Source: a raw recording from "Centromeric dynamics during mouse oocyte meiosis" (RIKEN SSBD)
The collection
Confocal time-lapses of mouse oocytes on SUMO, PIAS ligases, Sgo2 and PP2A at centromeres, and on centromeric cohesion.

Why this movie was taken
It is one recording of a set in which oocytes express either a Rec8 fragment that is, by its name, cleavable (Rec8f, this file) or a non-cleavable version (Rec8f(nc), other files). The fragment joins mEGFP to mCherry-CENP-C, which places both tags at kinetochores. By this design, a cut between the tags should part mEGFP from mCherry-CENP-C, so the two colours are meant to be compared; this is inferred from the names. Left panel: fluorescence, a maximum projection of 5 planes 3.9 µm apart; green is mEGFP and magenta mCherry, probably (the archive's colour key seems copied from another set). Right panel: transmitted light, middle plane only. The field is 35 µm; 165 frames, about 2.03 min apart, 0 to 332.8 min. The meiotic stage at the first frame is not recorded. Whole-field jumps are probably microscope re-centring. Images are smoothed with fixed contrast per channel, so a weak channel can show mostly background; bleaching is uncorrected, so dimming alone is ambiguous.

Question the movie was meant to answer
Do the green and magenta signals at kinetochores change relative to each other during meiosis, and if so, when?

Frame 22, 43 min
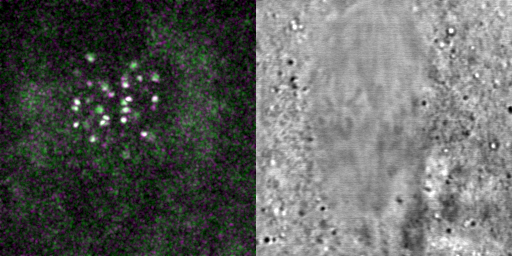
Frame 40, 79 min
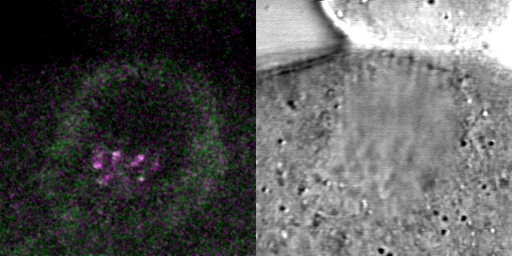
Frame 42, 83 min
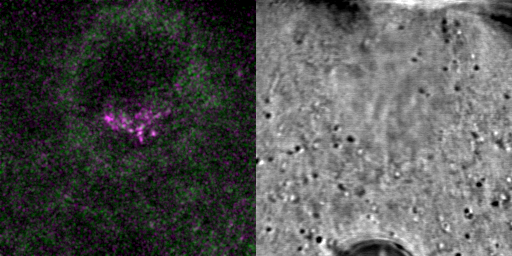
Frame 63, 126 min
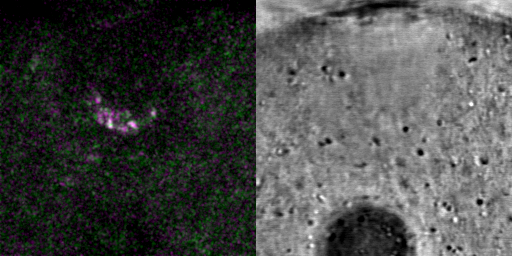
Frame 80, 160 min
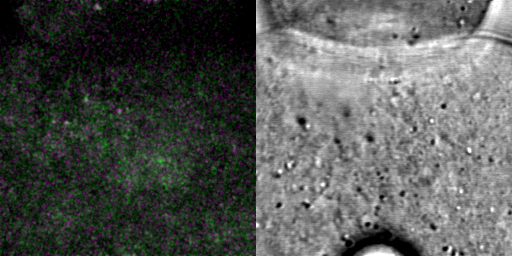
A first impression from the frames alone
The cleavage reporter refills soon after anaphase I, implying that CENP-C-bound reporter exchanges or loads at meiotic kinetochores between the divisions. Seen: mEGFP falls relative to mCherry-CENP-C from about 67 min in both sets. Foci carrying both tags return from about 101-106 min and are common by 122-126 min, while mCherry falls only modestly. A cut molecule cannot regain its mEGFP, so intact reporter must have joined or replaced cut copies. Inference: kinetochores exchange or load CENP-C during the meiosis I-II transition, once separase is restrained. The movie may therefore report CENP-C dynamics as well as separase activity. Slower mCherry maturation on new protein, or a different bound fraction at higher expression, could exaggerate the effect.

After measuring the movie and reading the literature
Cut kinetochore reporter regains green after anaphase I
In three of three mouse oocytes that divided with a cuttable two-colour kinetochore reporter, the green tag dropped as chromosomes separated and then partly or largely returned within about an hour, which suggests, but does not prove, that fresh uncut reporter joined or replaced the cut copies.

The deciding tests, bleaching or photoconverting the reporter before and after anaphase I, cycloheximide, and a separate measure of separase, could not be run. What follows establishes a change in signal and infers its cause.

The reporter links mEGFP to mCherry-CENP-C through a Rec8 fragment (record). In L9, green/red stays near 1.0-1.1 through more than an hour of metaphase I, then falls as homologues part, to 0.63-0.64 in both sets at frame 35 and about 0.35 some 20 min after onset. It then returns. From frames 43-47 to 60-65, green in the brightest foci doubles (0.145 to 0.303) while red falls 12%; the cluster total of green also rises, 110 to 173. Foci chosen by red alone agree, 0.27 to 0.66, and noise controls carry little green.

The dip and recovery occur in 3 of 3 cleavable oocytes that divided. Foci green rises 2.1, 2.4 and 1.4 fold in L9, L1 and L10 at nearly steady foci red. The one dividing non-cleavable oocyte shows no dip, nor do two that stayed in metaphase I. One control division is a thin comparison.

Several measurements weaken the case. In L10 the cluster total of green does not rise (396 to 366) while red falls by a quarter, so part of that recovery is loss of red. L1 totals are noisy. Absolute green has no significant trend over the whole recovery window in any oocyte, since both colours later dim. Red is clipped in some pixels, which may hide a fall. Maximum projection of widely spaced planes affects brightness, but it treats both colours alike and would not raise green without red. Late oocyte foci are too dim to show complete refilling. Polar-body recovery is clear only in L9 (0.54 early, 0.84-1.00 later).

The best account is that intact reporter reaches kinetochores after separase activity falls, joining or replacing cut copies. Steady foci red favours replacement, but slow mCherry maturation could make net addition look the same, and rebinding of the freed green fragment is not excluded. Nothing shows that exchange is confined to the meiosis I-II transition, as the first reader proposed: it may be continuous and invisible before the cut. Endogenous CENP-C was not examined.

The nearest opened paper reports CENP-C exchange in Drosophila oocyte prophase (PMC10721191); in chicken cells CENP-C is mobile in interphase but immobile in mitosis (PMC8942963). What is left as new is a possible case between the mouse meiotic divisions. The probable source, Ding et al. 2018, was not available, and its Fig. S4A may already plot this recovery.

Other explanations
1. Net loading of new reporter with immature mCherry, cut copies staying (about 20%). For: foci red is flat and mCherry can mature more slowly. The flat ratio of the single dividing non-cleavable oocyte argues weakly against a strong maturation effect. It is still loading.

2. Loss or bleaching of cut, red-only copies raises the ratio without new green (about 10% as the main cause overall; a likely contributor). For: cluster red falls in L9 and L10, and in L10 cluster green does not rise. Against: foci green rises 1.4-2.4 fold in 3 of 3, and cluster green rises in L9.

3. Freed mEGFP-Rec8f fragment rebinds centromeres (about 5%). Against: it would have to rebind strongly after dilution. No movie here tests it.

4. Projection, depth, crowding, chromatic shift, clipping or noise (about 5% for L9 frames 43-65). Maximum projection of 5 planes 3.9 µm apart can miss or merge foci and change brightness, but it samples both colours in the same planes, and foci red does not rise with green. Small shift, red-only picking, noise controls and the dividing non-cleavable oocyte argue against. These do limit absolute amounts and the late ratio.

5. A protected uncut subset becomes visible as cut copies leave (below 5%): would not raise foci green.

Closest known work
Nearest opened: PMC10721191 (passages): in Drosophila oocytes, centromeric CENP-C exchanges with a cytoplasmic pool during prophase I; it also says mouse oocytes load CENP-C in prophase I. Same: CENP-C exchange in oocytes. Left as new: a sign of it between meiosis I and II in mouse, within about an hour, for an expressed fusion.

PMC8942963 (passages): FRAP in chicken DT40 cells; CENP-C mobile in interphase, immobile in mitosis, residence above 400 s. Differs: somatic, metaphase held by APC/C inhibition. A residence of that order does not by itself forbid exchange over tens of minutes.

PMC12017502 (passages): histone-anchored Scc1 and Rec8 separase sensors in mouse oocytes with eGFP/mCherry ratios. Same: green lost at anaphase I. No refilling in the passages read.

PMC12436617 (passages): chromosome-anchored Scc1 sensor in mouse oocytes; cyclin B1-dependent separase inhibition needed after anaphase I. No refilling in the passages read.

PMC9656630 (passages): review; separase active in meiosis I, inactivated on the way to meiosis II.

PMC8629431 (passages): centromeric REC8 cleavage and CENP-C-targeted TEV. No refilling in the passages read.

PMC8013787 (passages): cohesin deprotection at meiosis II; nothing on sensors in the passages returned.

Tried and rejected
- Cluster totals: noisy because the dark spindle zone biases background (L1 green total negative around frame 84). Reported, including L10 where green does not rise, but foci are the main measure.
- Logistic half-times: poorly constrained (L9 40±20 min, L1 50±6 min, L10 failed). Not used.
- Monotonic trend in absolute green over the whole window: not significant in any of three. In mutL6 green and red both fall over its window (rho -0.84 and -0.75).
- Late oocyte ratio near 1 as proof of full refilling: rejected, noise peaks give the same.
- L1 polar body, frames 150-165 (ratio 1.04, red 0.149): rejected, near noise. L10 polar body was not measured.
- Two non-cleavable movies (mut_L1, mut_L7 of 160224) were not opened: limit of five reached.

